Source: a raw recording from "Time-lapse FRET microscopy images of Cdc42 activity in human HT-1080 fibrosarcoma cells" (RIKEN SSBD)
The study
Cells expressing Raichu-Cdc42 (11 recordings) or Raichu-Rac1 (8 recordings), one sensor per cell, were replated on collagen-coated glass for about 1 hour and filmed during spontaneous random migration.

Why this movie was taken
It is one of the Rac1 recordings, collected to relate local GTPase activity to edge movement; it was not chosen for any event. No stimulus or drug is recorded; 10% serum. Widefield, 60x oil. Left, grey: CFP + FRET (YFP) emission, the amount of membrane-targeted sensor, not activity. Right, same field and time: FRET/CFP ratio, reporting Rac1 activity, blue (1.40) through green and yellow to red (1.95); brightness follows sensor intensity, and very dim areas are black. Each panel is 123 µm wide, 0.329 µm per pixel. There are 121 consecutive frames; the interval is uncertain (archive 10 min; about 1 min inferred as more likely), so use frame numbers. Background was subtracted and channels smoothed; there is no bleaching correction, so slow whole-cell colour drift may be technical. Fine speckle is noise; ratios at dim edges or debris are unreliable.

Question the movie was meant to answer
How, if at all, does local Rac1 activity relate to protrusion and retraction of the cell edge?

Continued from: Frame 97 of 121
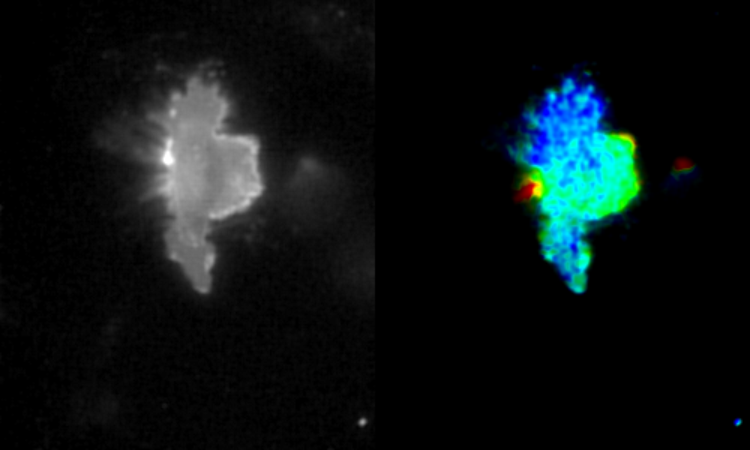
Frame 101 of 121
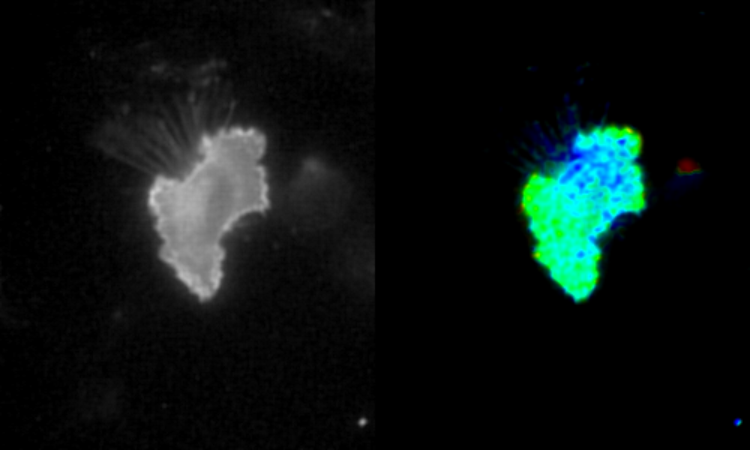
The cell finishes withdrawing its upper tip and moves Rac1 activity toward the opposite side and former tail. The tip, already low but extended at frame 97, recoiled about 20 µm by frame 98, leaving a sensor-rich clump and a fan of retraction fibres, probably as adhesions yielded to myosin tension. The clump dispersed by about frame 100 as its low-ratio patch shrank, consistent with unfolding.

The side I called withdrawing at frame 97 is now a front: a ruffled bud appeared there at frame 98 and widened along the margin, reaching about 4 µm further out. Its extreme ratio faded while sensor-bright membrane stayed active, so some of that activity was probably real. Activity also rose through the tail from frame 98 as it widened from about 15 to 20 µm.

The flank lobe advanced only 2–3 µm. Its activity fell across the interior and much of the side margin by frames 100–101, leaving active corners, while its lower edge drew into a concavity. That lobe may retract next.

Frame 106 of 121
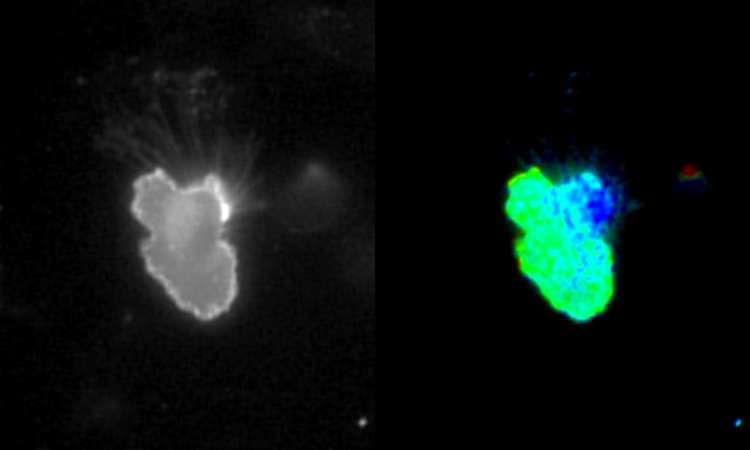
The cell dismantles the flank lobe, as suspected at frame 101, and the former tail becomes a broad front. Rac1 activity in the lobe, already falling at frame 101, drops much further by frame 103 at base and corners alike, the corners staying relatively higher, as before. The outline is largely intact at frame 102, narrowing and ragged by frame 103. Only the lower corner is still raised at frame 104; this corner persists as a spike at frame 105, probably held by a last adhesion, and recoils by frame 106. The margins end up about 13–16 µm inside, leaving retraction fibres and a sensor-rich clump whose own low ratio is unreliable. Loss again starts first, then overlaps withdrawal, fitting contraction against failing adhesions.

Meanwhile the tail, already active at frame 101, advances about 6 µm and widens from about 20 to 28 µm, filling the lower concavity. The side bud rounds into an active lobe about 5 µm further out. Both outgrowths began before the final recoil, so that release cannot have triggered them.

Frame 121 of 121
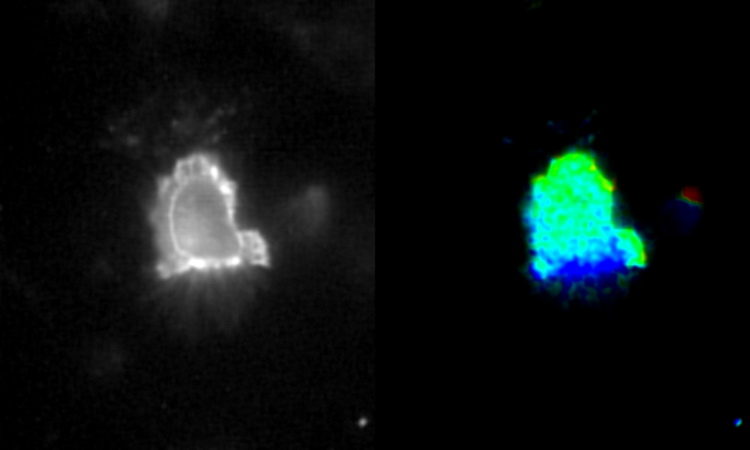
The cell reverses once more, losing the broad lower front described at frame 106. That front keeps advancing through frame 113, about 10 µm out and 42 µm wide, but by then only its margin still has raised Rac1 activity. By frame 116 low activity has spread through one side, already ragged but still mostly extended. It tapers by frame 119 and ends about 25 µm inside by frame 121, leaving retraction fibres and a sensor-rich clump of unreliable ratio, probably as adhesions yield to contraction. The upper side lobe likewise turns low by frame 111 while extended, and withdraws by frame 113.

Activity returns to the upper tip by frame 116, before the main recoil, and it advances about 6 µm; a small active lobe persists on the flank.

Across the movie, high Rac1 usually accompanies protrusion and its loss usually precedes or overlaps retraction. Rac1 probably sustains fronts, but one recording cannot show that it initiates them or that its loss causes collapse.

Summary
The HT-1080 cell explores collagen by repeatedly building and dismantling protrusions, and never keeps one front. In other migrating cells, GEF-loaded Rac1 drives Arp2/3 actin branching, while GAPs and RhoA-myosin contraction favour withdrawal. Here, Rac1 activity was concentrated in ruffled fronts and moved as fronts changed.

The compact cell (frame 1) made short-lived competing lobes until about frame 34. It stretched between opposing fronts (frames 38–62), seemed to polarise at frame 51, then reversed: the lower lobe collapsed at frames 40–43 and the upper front at frames 63–68. Further reversals followed at frames 76–82, 88–91, 93–98 and 102–106. The last broad front was lost by frame 121, leaving a smaller cell with an active upper margin and flank lobe opposite a quiet, fibre-trailing edge.

Most collapses ran in one order: activity fell, the margin became ragged, then the lobe recoiled, probably as adhesions yielded to myosin tension. The nucleus ended only about 20–25 µm from its start.

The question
Partly answered. Local Rac1 activity and edge movement rose and fell together, within about one frame (rank correlation about 0.6), and not merely because rims are brighter in ratio than interiors. Three other Rac1 cells showed the same association (0.4–0.6); in one of them high activity lingered for up to three frames after the edge moved. New membrane was most active when just formed and faded over about six frames.

Before large withdrawals (29 of at least 6 µm), activity in the doomed membrane started to slip two to three frames ahead; it was below the level typical of its distance from the edge in 86% of them the frame before the last, and in 97% in the last. Lobes were then often still extended and evenly filled with sensor (frames 31–34, 40–43, 58–62, 77–82, 93–97). Sometimes loss and withdrawal overlapped (frames 44–45, 64–66). In fibroblasts too, edge Rac1 is on during protrusion and stalling and off during retraction [PMC4766498].

Onset is unresolved: activity and outgrowth appeared together (frames 26–31, 87–90). A lead of about 40 s before protrusion, as reported elsewhere [PMC8942371], could be invisible if frames are about 1 min apart. Rac1 therefore probably sustains fronts; whether it starts them is open. Thickness, debris, the uncertain interval and lack of perturbation prevent causal conclusions.

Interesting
1. Rac1 falls across a whole lobe, base and tip together (frames 41, 44, 59–66, 98–103); tips look spared because they start higher. A lobe-wide switch, perhaps RhoA acting through ROCK, which can inhibit Rac1 [PMC7380942], may end each front. Moderate confidence in the pattern, low in the cause. Test by imaging Rac1 and RhoA together with a volume marker, and by inhibiting ROCK.

2. One front gained activity while its rival lost it, before the rival recoiled (frames 58–65), which suggests competition for limited Rac1 activators rather than released tension. Low confidence: at frames 77–80 the survivor only held its level. Test by activating Rac1 optogenetically in one lobe while measuring the others and membrane tension.

3. Recoiled lobes left sensor-rich clumps that dispersed over a few frames (43–49, 68–75, 98–100). Folded membrane may be a reserve for later protrusions. Moderate confidence in unfolding, low in reuse; endocytosis is an alternative. Test by photoconverting membrane in a clump and following it, with endocytosis blocked and by electron microscopy.

